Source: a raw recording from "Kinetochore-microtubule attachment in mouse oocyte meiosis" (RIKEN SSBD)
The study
The authors ask how the stability of attachments between kinetochores and microtubules is regulated in space and time during meiosis I in mouse oocytes, examining Aurora B/C kinases and PP2A phosphatase.

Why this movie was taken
It is one of several recordings of oocytes expressing different PP2A regulatory subunits (B56, B55, PR72), each fused to three mEGFPs, apparently made to compare where the subunits are located. This oocyte expresses B56 (by the folder name; the isoform is not given). No drug or other treatment is recorded. Left panel: confocal fluorescence, maximum projection of 17 planes 1.5 µm apart; green is the B56 fusion, magenta is H2B-mCherry (chromosomes). Right panel: transmitted light, middle plane only. The field is 30 µm wide; 66 frames, about 15 min apart, from 0 to 976 min; one frame is missing and black. The stage at the first frame is not recorded. Whole-field jumps are probably re-centring on the chromosomes. Images are smoothed, gamma 0.8, with fixed contrast per channel for this movie; bleaching is uncorrected. Projection hides depth, and a weak channel may show mostly background. The recording was not selected for its content and may be uneventful.

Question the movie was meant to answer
Where is the B56 fusion relative to the chromosomes, and does its distribution or intensity change over the recording?

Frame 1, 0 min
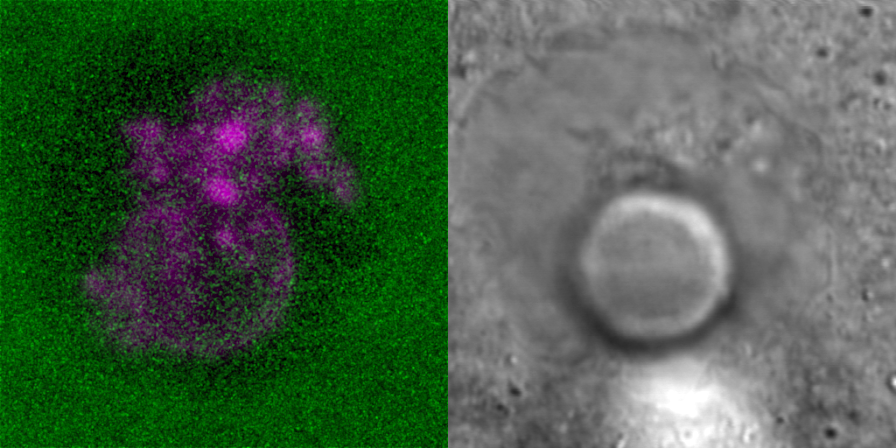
This mouse oocyte is still arrested in prophase I, with its nucleus (the germinal vesicle) intact. Transmitted light shows a smooth nucleoplasm bounded by a faint envelope against granular cytoplasm, and inside it one large, round nucleolus. H2B-mCherry marks decondensed chromatin wrapped around that nucleolus and spreading beside it; the brightest clumps are probably clustered pericentromeric heterochromatin. No separate bivalents have formed.

The B56 fusion fills the cytoplasm and is depleted from the nucleus, even though the projection adds any cytoplasm above and below it. The envelope therefore probably keeps most of this PP2A subunit away from the chromosomes, and no enrichment on chromatin is visible.

In oocytes generally, CDK1 activation breaks the envelope down, the chromosomes condense, and a spindle assembles without centrosomes. Each bivalent must then attach its homologous kinetochores to opposite poles. Aurora B/C phosphorylates kinetochore proteins and destabilises their microtubule attachments, allowing errors to be corrected. In mitotic cells, B56 brings PP2A to kinetochores through BubR1 and to centromeres through shugoshin, and different B56 isoforms prefer different sites (PMC6398977); there it opposes Aurora phosphorylation. How far this holds in oocytes is less settled, because BubR1 need not sit at kinetochores to stabilise attachments in meiosis I (PMC7072534). The recording can test whether B56 gains access to the chromosomes once the envelope is gone, and whether it accumulates at kinetochores as meiosis I proceeds.

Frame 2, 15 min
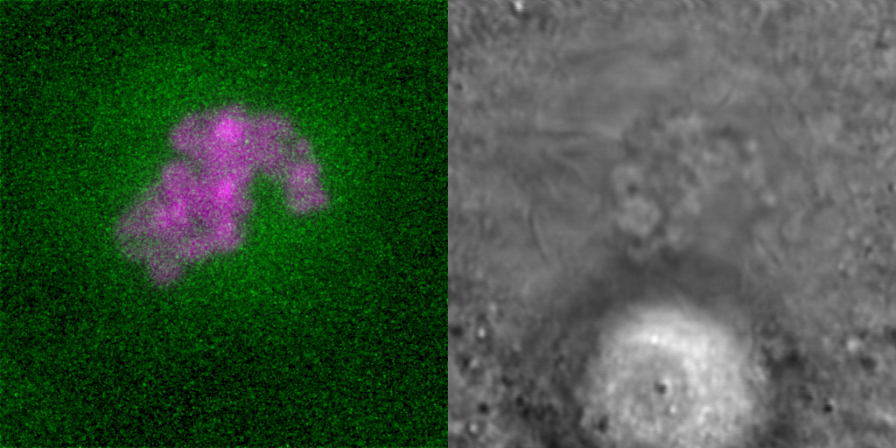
The oocyte has resumed meiosis: within this 15 min interval its nuclear envelope has broken down. The B56 fusion now fills the space that excluded it, right up to the chromosomes, and the smooth nuclear outline is gone. In oocytes, CDK1 activity triggers this breakdown.

The chromatin has lost its rim around the nucleolus and contracted into a brighter, lobed mass, consistent with condensation, though individual bivalents are still unresolved. The nucleolus is no longer recognisable and has probably dispersed. The round body now in view lies apart from the chromatin, near an out-of-focus bright spot seen earlier, so it is more likely a separate inclusion, perhaps injection oil.

B56 is now brighter around the chromosomes than in the distant cytoplasm. This halo may reflect the organelle-poor former nucleoplasm or early binding to microtubules, although a change of focal depth could contribute. B56 shows no clear kinetochore foci: it has gained access, but recruitment there is not yet visible.

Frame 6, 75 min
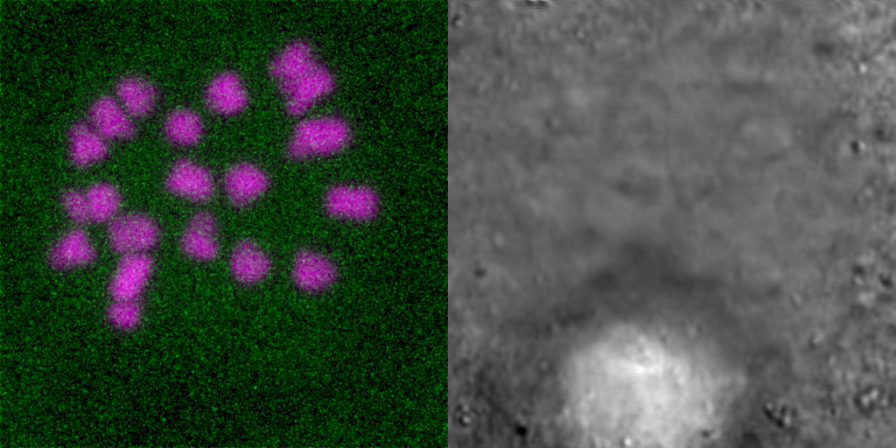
The oocyte has resolved its chromatin into separate, compact bivalents and scattered them, marking entry into prometaphase I. H2B-mCherry shows a lumpy mass at 30 min, bivalents breaking apart by 45 min, and about 18 bodies by 75 min. Mouse oocytes have 20 bivalents, so some probably overlap. Condensation, probably driven largely by condensin, explains the compaction. The spreading, from roughly 14 to 22 µm across, more likely needs microtubules: in other mouse oocytes, microtubules first form an apolar sphere around the chromosomes (PMC12457643), and its growth would push bivalents outward. Tubulin is unlabelled, so that remains inference. No metaphase plate has formed.

The B56 fusion dims overall, but it still fills a rounded zone about 20 µm wide around the bivalents, roughly 1.4 times brighter than the cytoplasm outside. The halo has widened with the bivalents rather than dispersed. The zone is granule-poor, so B56 may simply occupy space that organelles are kept out of: in worm oocytes, even inert GFP concentrates in the former nuclear space this way (PMC11222656). Binding to an early spindle could add to it. The bivalents are slightly dimmer than the gaps between them and carry no B56 foci, so any kinetochore pool is below detection, consistent with, but not proof of, low phosphatase there while attachments should still be labile.

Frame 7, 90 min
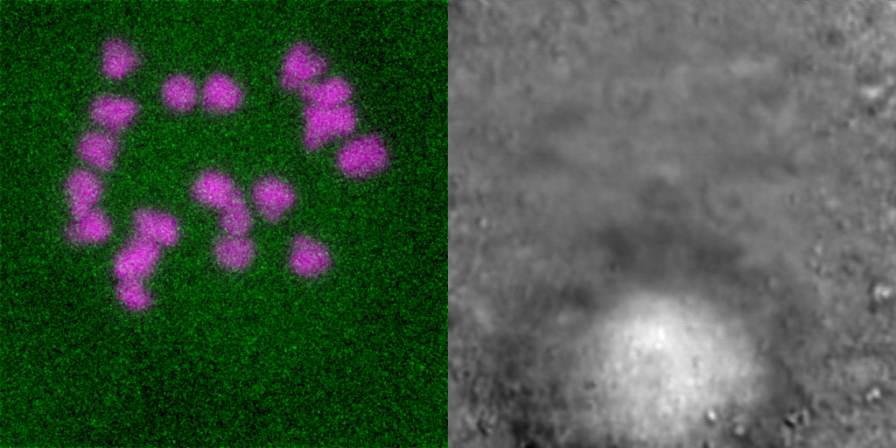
The oocyte is still in prometaphase I, and its bivalents are now shifting position more than spreading: the group still spans about 22 µm, as at 75 min, so the outward phase seems to have paused. Many bivalents now form arcs along the edges of the group, with a second cluster nearer the middle and a chromosome-poor gap of several micrometres between them. This suggests bivalents sliding over the surface of a microtubule mass. In other mouse oocytes such movements lead to a ring-like "prometaphase belt" around the early spindle (PMC12457643), but here the arrangement is only partial, and projection or rotation of the group could mimic it. Individual bivalents cannot be followed confidently across 15 min.

The B56 fusion is perhaps slightly brighter than before and still fills the rounded zone that the bivalents occupy, about a quarter brighter than the cytoplasm beyond. The zone has no long axis yet, as expected of a spindle region that is not bipolar, although organelle exclusion alone could produce it. No paired foci mark the bivalents; the faint speckles over them are no stronger than noise. Kinetochore recruitment is therefore still undetected while the bivalents remain unaligned.

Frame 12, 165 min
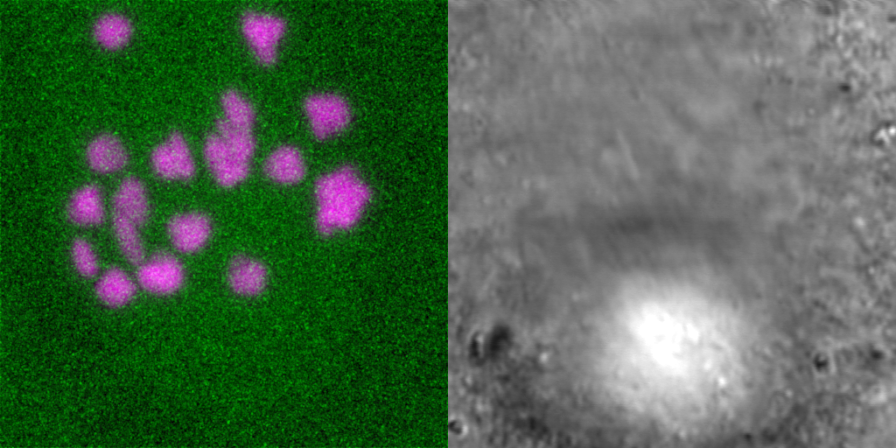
The oocyte remains in prometaphase I, and its bivalents keep rearranging without congressing. The arcs seen at 90 min break up by 120 min, so they did not mature into a prometaphase belt; that partial arrangement was transient or a projection effect. The bivalents still occupy a patch roughly 20 µm across, with no common axis.

From about 135 min, several bivalents look tapered or elongated rather than round. One keeps its pointed tip through 165 min, and a thin, rod-like body appears at the group's edge. Microtubules may be pulling on kinetochores and stretching these bivalents, but rotation into side view or overlap could give the same shapes. Continued movement fits weak, changeable attachments, which this movie cannot test directly.

The B56 fusion keeps its zone around the bivalents, 1.2–1.3 times brighter than the flanking cytoplasm. The zone is rounded at 105–135 min and reaches further along one direction by 165 min, which may mark the spindle region beginning to lengthen. Overall B56 brightness peaks at 105 min, drops by 120 min and recovers by 165 min, so no lasting trend emerges, and no paired foci stand out above noise.

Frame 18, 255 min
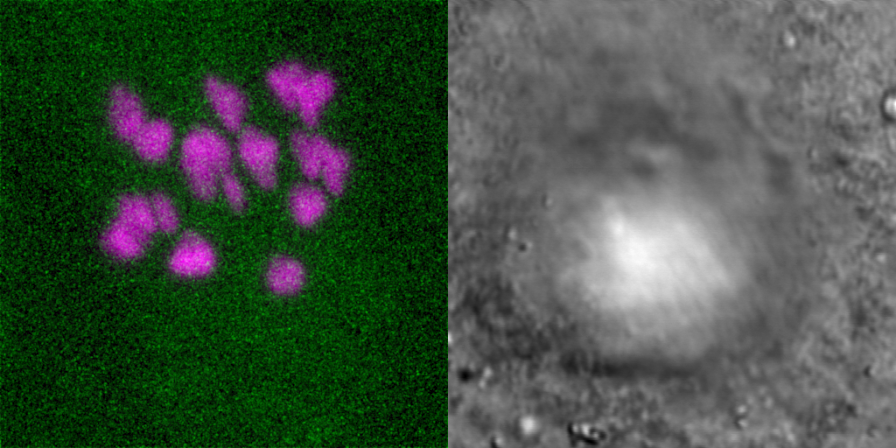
The bivalents have begun to gather and share an orientation, so the oocyte appears to be building a bipolar spindle axis, though it remains in prometaphase I. From 195 to 210 min most draw into a broad, uneven band. By 225 min many are elongated along roughly the same direction, across the band, and several keep that orientation to 255 min. Opposing pulls on homologous kinetochores would produce this stretching, but biorientation is not shown directly.

Congression is incomplete: the band loosens again by 255 min, two bivalents stay on one side, and a lone outlier present until 240 min has either joined the group or left the imaged volume. The group still shrinks from about 20 to 16 µm. Fine streaks in transmitted light lie within about 25° of the stretched bivalents and may be spindle fibres, although the bright, out-of-focus body complicates that reading.

The B56 fusion reports the same axis. Its zone has drawn out by 225 min into a band about 16 µm wide that passes through the bivalents and runs on past them, roughly parallel to their stretch and to the streaks. In other mouse oocytes the spindle changes from a sphere to an elongated, bipolar shape at this stage (PMC12457643), so B56 probably fills or weakly binds the lengthening spindle region. Its overall level fluctuates and ends dimmer, without paired foci. Detectable kinetochore enrichment has therefore not accompanied this early alignment.

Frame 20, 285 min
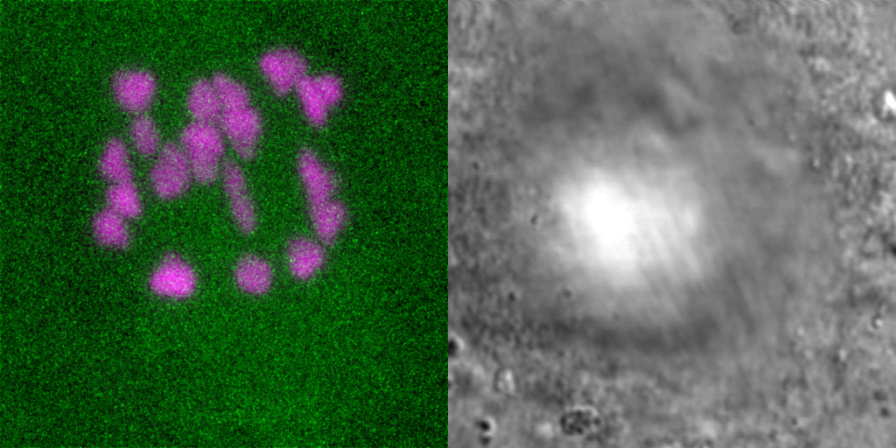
The oocyte is still in prometaphase I: its bivalents keep the shared orientation that appeared by 225 min, but they are not converging on an equator. By 270 min they have loosened into an open ring, and by 285 min three rounded bivalents lie on one side, across a gap from the central cluster. The group still spans about 16–17 µm, so the earlier contraction has stalled. This suggests that axis formation is running ahead of congression.

A slender central body lengthens from about 3 to 5 µm and now looks two-lobed, as expected if homologous kinetochores are pulled apart while chiasmata hold; two overlapping bivalents could look the same. The fine streaks in transmitted light persist, within about 20° of it, strengthening their reading as spindle fibres. The rounder bivalents may be less stretched or seen end-on.

The B56 fusion brightens overall by 285 min, within its earlier fluctuations. It still forms the elongated band along the spindle axis, brightest on the side of the three rounded bivalents and extending beyond them, while the cytoplasm on either flank stays dimmer. It forms no paired kinetochore foci above noise.

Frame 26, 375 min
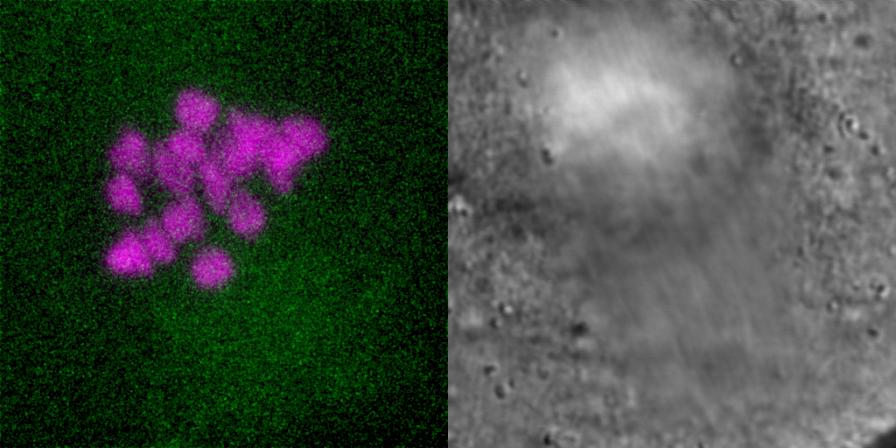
The oocyte is gathering its bivalents more tightly and has reached late prometaphase I, or a metaphase seen at a tilt. The open ring persists through 330 min, then closes into a broad band by 345 min, with several stretched bivalents sharing an axis and one left well outside it. By 375 min that outlier is near the others, and the group has shrunk from about 17 to 15 µm. Congression has therefore resumed, probably through kinetochore pulling and motors pushing chromosome arms, but no edge-on plate is visible. Many bivalents look rounder again, so they have tilted or the stretching seen at 345 min was not maintained.

The B56 band along the spindle axis sharpens into a clear lobe on one side of the chromosomes, about 1.5–2 times the flanking cytoplasm from 330 min and still present when overall signal drops at 375 min. It overlaps a granule-poor region with fine streaks, plausibly one half of the spindle; weak microtubule binding or exclusion of organelles could explain it. A faint B56 patch at the lobe's far end at 300–330 min, about 18–19 µm from the middle of the bivalents, may mark a spindle pole, but it barely exceeds noise. The bivalents still show no paired B56 foci, so kinetochore enrichment remains undetected.

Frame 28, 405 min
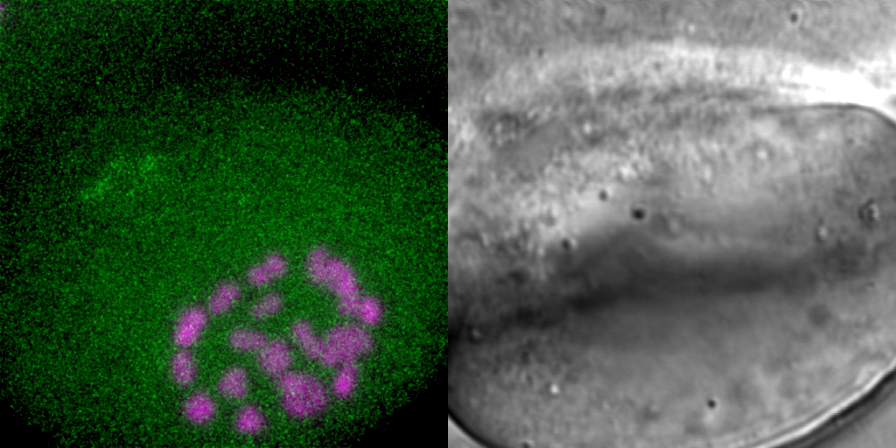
The oocyte has completed anaphase I and is now extruding its first polar body. By 390 min the bivalents have split into two sets at least 18 µm apart: one nearing the cortex, with about 20 small bodies, as expected for homologues segregating as paired sister chromatids. The other is leaving the field. APC/C probably activated separase, which cleaved arm cohesin. By 405 min a furrow encloses the cortical set in a rounded compartment, probably the polar body, and its chromosomes have spread into a partial ring. A separation this wide within one 15 min interval shows that anaphase was fast once triggered.

The B56 fusion spreads through the granule-poor zone between the sets at 390 min, reaching around the cortical set at about twice the level of the cytoplasm beside it. By 405 min it gives its first sharply defined structure: streaks about 5 µm long between the sets, plausibly pinched central-spindle microtubules. The compartment also brightens diffusely, though refocusing may contribute. B56-PP2A generally protects centromeric cohesin in meiosis I (PMC12436617), yet no clear centromeric foci appear.

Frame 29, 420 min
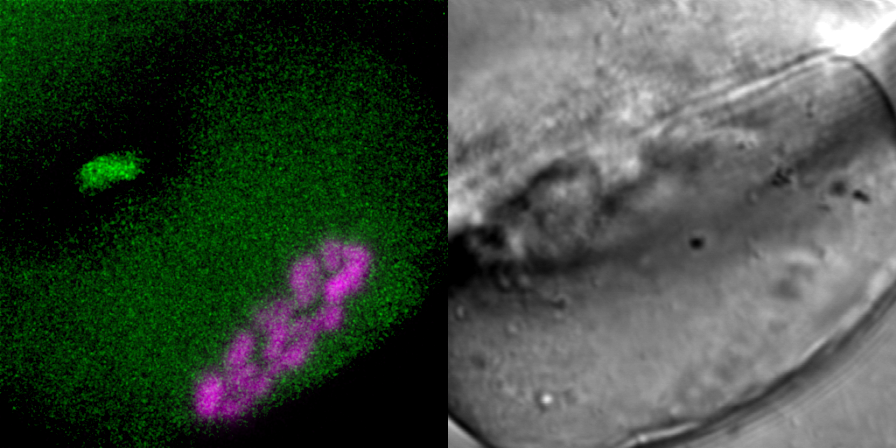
The oocyte has nearly finished polar body extrusion, and its B56 fusion is now concentrated at what is almost certainly the midbody. The streaks of 405 min have compacted into one bright body about 5 by 2 µm, lying in a B56-poor cleft between the oocyte and the compartment holding the H2B-mCherry set. This supports reading those streaks as central-spindle microtubules, which the contractile ring has probably squeezed into a bundle. Because little cytoplasmic signal surrounds it, the brightness reflects real enrichment, perhaps through binding to midbody proteins. Transmitted light shows clearer membrane lines along the cleft, but abscission cannot be judged.

The polar body's chromosomes have gone from a spread partial ring to a lumpy bar about 16 µm long and 5 µm wide, parallel to the outer membrane. They may be clustering, or the set may be a disc now seen edge-on. They carry no B56 foci, so the fusion's strongest site so far is between the chromosome sets, not at centromeres.

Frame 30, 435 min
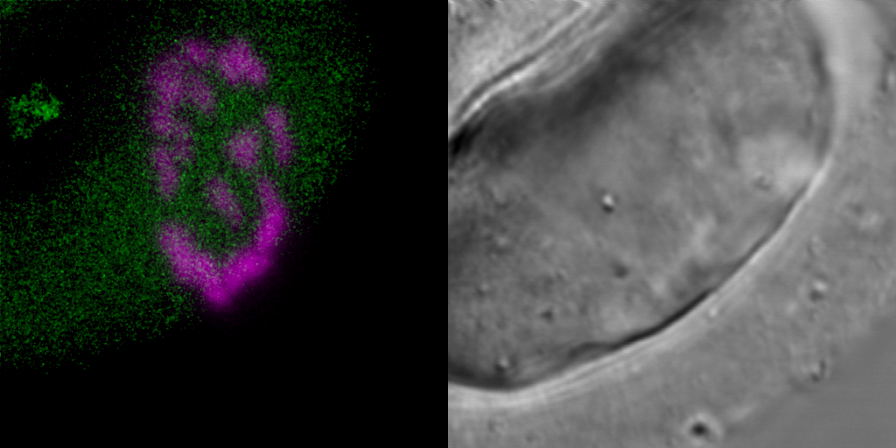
The polar body's chromosomes now form a hollow, elongated ring, about 18 by 9 µm, with two or three bodies inside it. That weakens the clustering reading of the 420 min bar, which was more probably a ring or disc seen nearly edge-on, since its long dimension was similar. The set has probably tilted or spread within the polar body. One end lies against the outer edge, where H2B-mCherry fuses into a continuous bright arc, so chromosomes may be pressed on the cortex or overlapping. They remain condensed, with no nucleus visible.

The B56-marked midbody persists in the cleft but looks rounder, about 3 to 4 µm across, dimmer and patchier. Cytoplasmic B56 signal is dimmer in the same frame, so a change of focal position or viewing angle can account for much of this; a single dim frame does not show that midbody microtubules are disassembling. Membrane lines still mark the cleft, without showing whether abscission has occurred. The chromosomes still carry no B56 foci.

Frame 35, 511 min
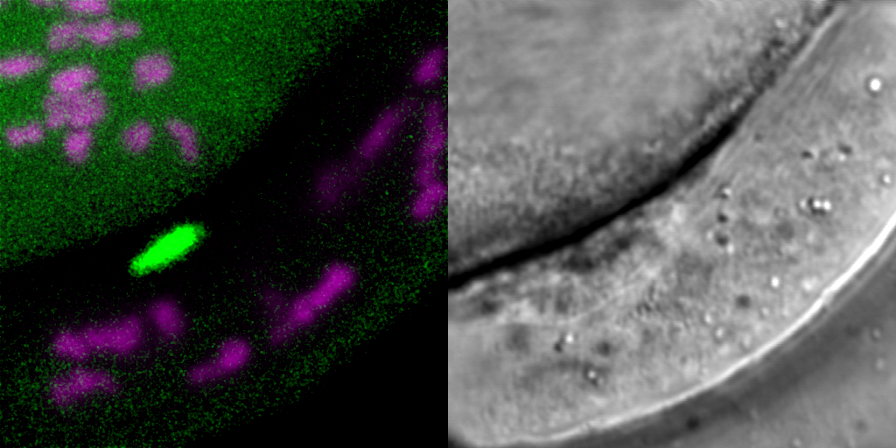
The oocyte has kept its own chromosomes condensed after meiosis I: about ten separate H2B-mCherry bodies come into view at 511 min beneath the cortex facing the polar body, with no nucleus or plate. This fits direct entry into meiosis II, probably prometaphase II, though much of the set lies outside the field. They show no paired B56 foci above the bright cytoplasm.

The polar body's chromosomes lose their ring. It opens by 465 min, stretches by 480 min and breaks into clumps spanning about 30 µm by 511 min. They stay condensed; without an organised spindle they may be drifting apart or being carried by the cortex. B56 signal there is much dimmer than in the oocyte, although focal depth could contribute.

The B56-marked midbody persists as a compact body about 6 by 2 µm lying along the cleft. Its brightness swings between frames, dipping sharply at 480 min, but ends at more than twice its 420 min total, with its centre at the limit of the display. B56 is therefore retained there and may still be accumulating, unless the body has simply come into better focus. The lengthwise orientation suggests a flattened midbody or disc seen edge-on; abscission remains undetermined.

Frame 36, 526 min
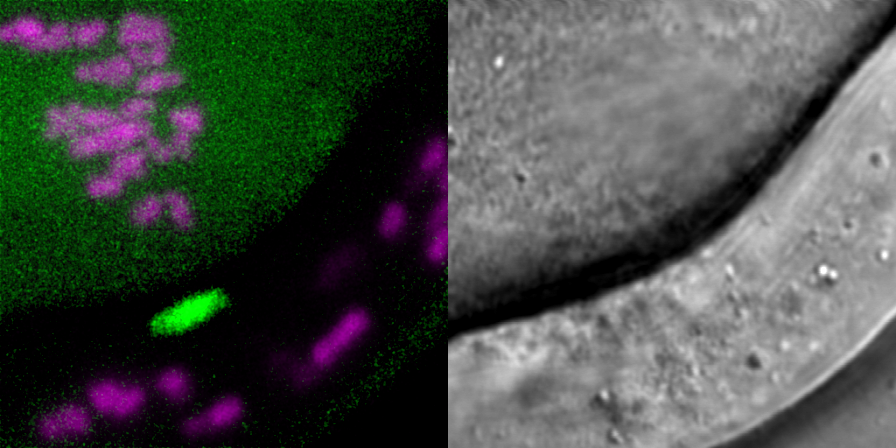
The oocyte still appears to be in prometaphase II: its condensed chromosomes lie in a broad, irregular patch without a plate. More of the set is visible because the field has shifted. Measured from the midbody, the bodies already in view have barely moved, so this is not a fresh migration. Several are elongated roughly parallel to one another, and a few look V-shaped or bilobed, as expected for sister chromatids joined near their centromeres, although touching chromosomes could look similar. A smooth, faintly streaked zone beside them in transmitted light may be the forming meiosis II spindle, excluding organelles.

The B56 fusion is somewhat brighter around these chromosomes than nearer the cortex, in a broad band without a sharp outline. This may be the same organelle-poor spindle region, but the thinning of the cell toward its edge also contributes. It forms no foci. The midbody remains about 6 by 2 µm, bright and aligned with the cleft, so B56 is stably retained there after furrowing.

The polar body's chromosomes remain as condensed, scattered clumps with little B56 signal and no sign of a re-formed nucleus.

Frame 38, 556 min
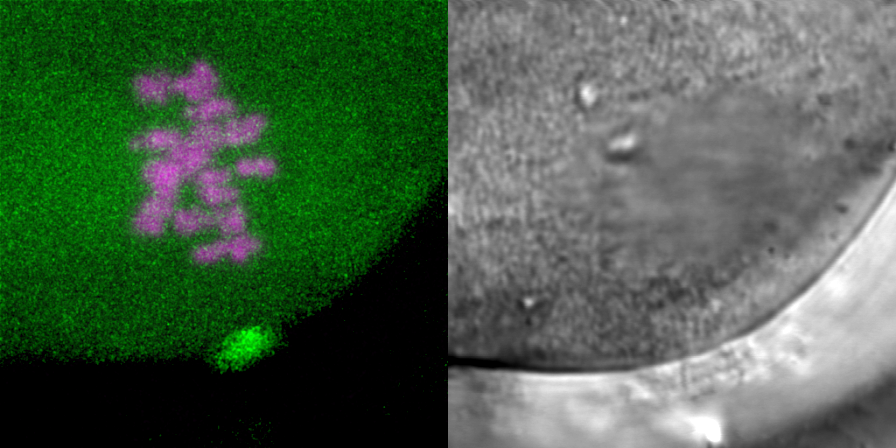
The oocyte is organising its meiosis II chromosomes, which tighten from a patch more than 13 µm across to an uneven band about 10 by 14 µm, with almost the whole set now in view. At 541 min they were still in loose groups, so most of the gathering comes in the last 15 min. Several elongated chromosomes lie across the band, parallel to fine streaks in a now clearer granule-poor zone between them and the cortex. This strengthens the spindle reading of 526 min and suggests late prometaphase II congression along a bipolar axis, although rotation could also narrow the patch.

The B56 fusion brightens around the chromosomes, to a level last seen at 105 min, and forms a band extending from them on both sides along the direction of the elongated chromosomes. It probably fills the forming spindle region, where granules are scarce. It shows no paired centromeric foci. Its midbody pool persists at the oocyte's edge, but looks shorter and dimmer, about 4 by 3 µm.

The polar body's chromosomes have left the imaged volume. Because the transmitted-light focus changed too, this is no evidence that they degraded.

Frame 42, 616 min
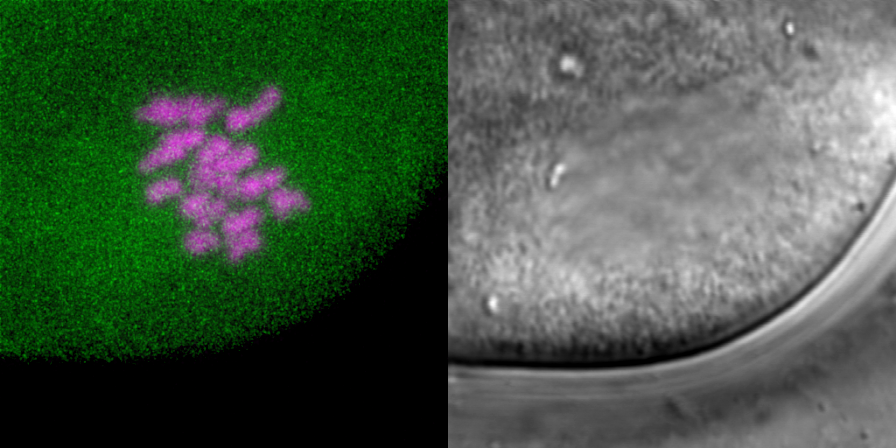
The oocyte remains in prometaphase II: its chromosomes loosen, then regather without forming a plate. The band seen at 556 min opens into separate, mostly elongated bodies by 571 min and reaches about 16 µm across at 586 min, before tightening to roughly 12 µm by 616 min. My reading of late congression at 556 min was therefore premature, although tilting of the set could contribute. Many chromosomes now share an oblique axis, parallel to streaks in an oval, granule-poor zone extending beyond them on both sides. This supports a bipolar spindle exerting tension on sister kinetochores; attachment itself is not shown.

The B56 fusion now outlines the same axis: a spindle-shaped zone about 19–23 by 9 µm surrounds the chromosomes and reaches past them on both sides, about a quarter brighter than the cytoplasm around it. It coincides with the granule-poor region, so exclusion of organelles may explain it without specific microtubule binding. No paired centromeric foci appear, and the overall signal is somewhat dimmer from 586 min. The midbody signal is only a trace at 571 min and absent by 586 min. Because the polar body's granular material also leaves view, the midbody has probably moved outside the imaged volume, so disassembly cannot be inferred.

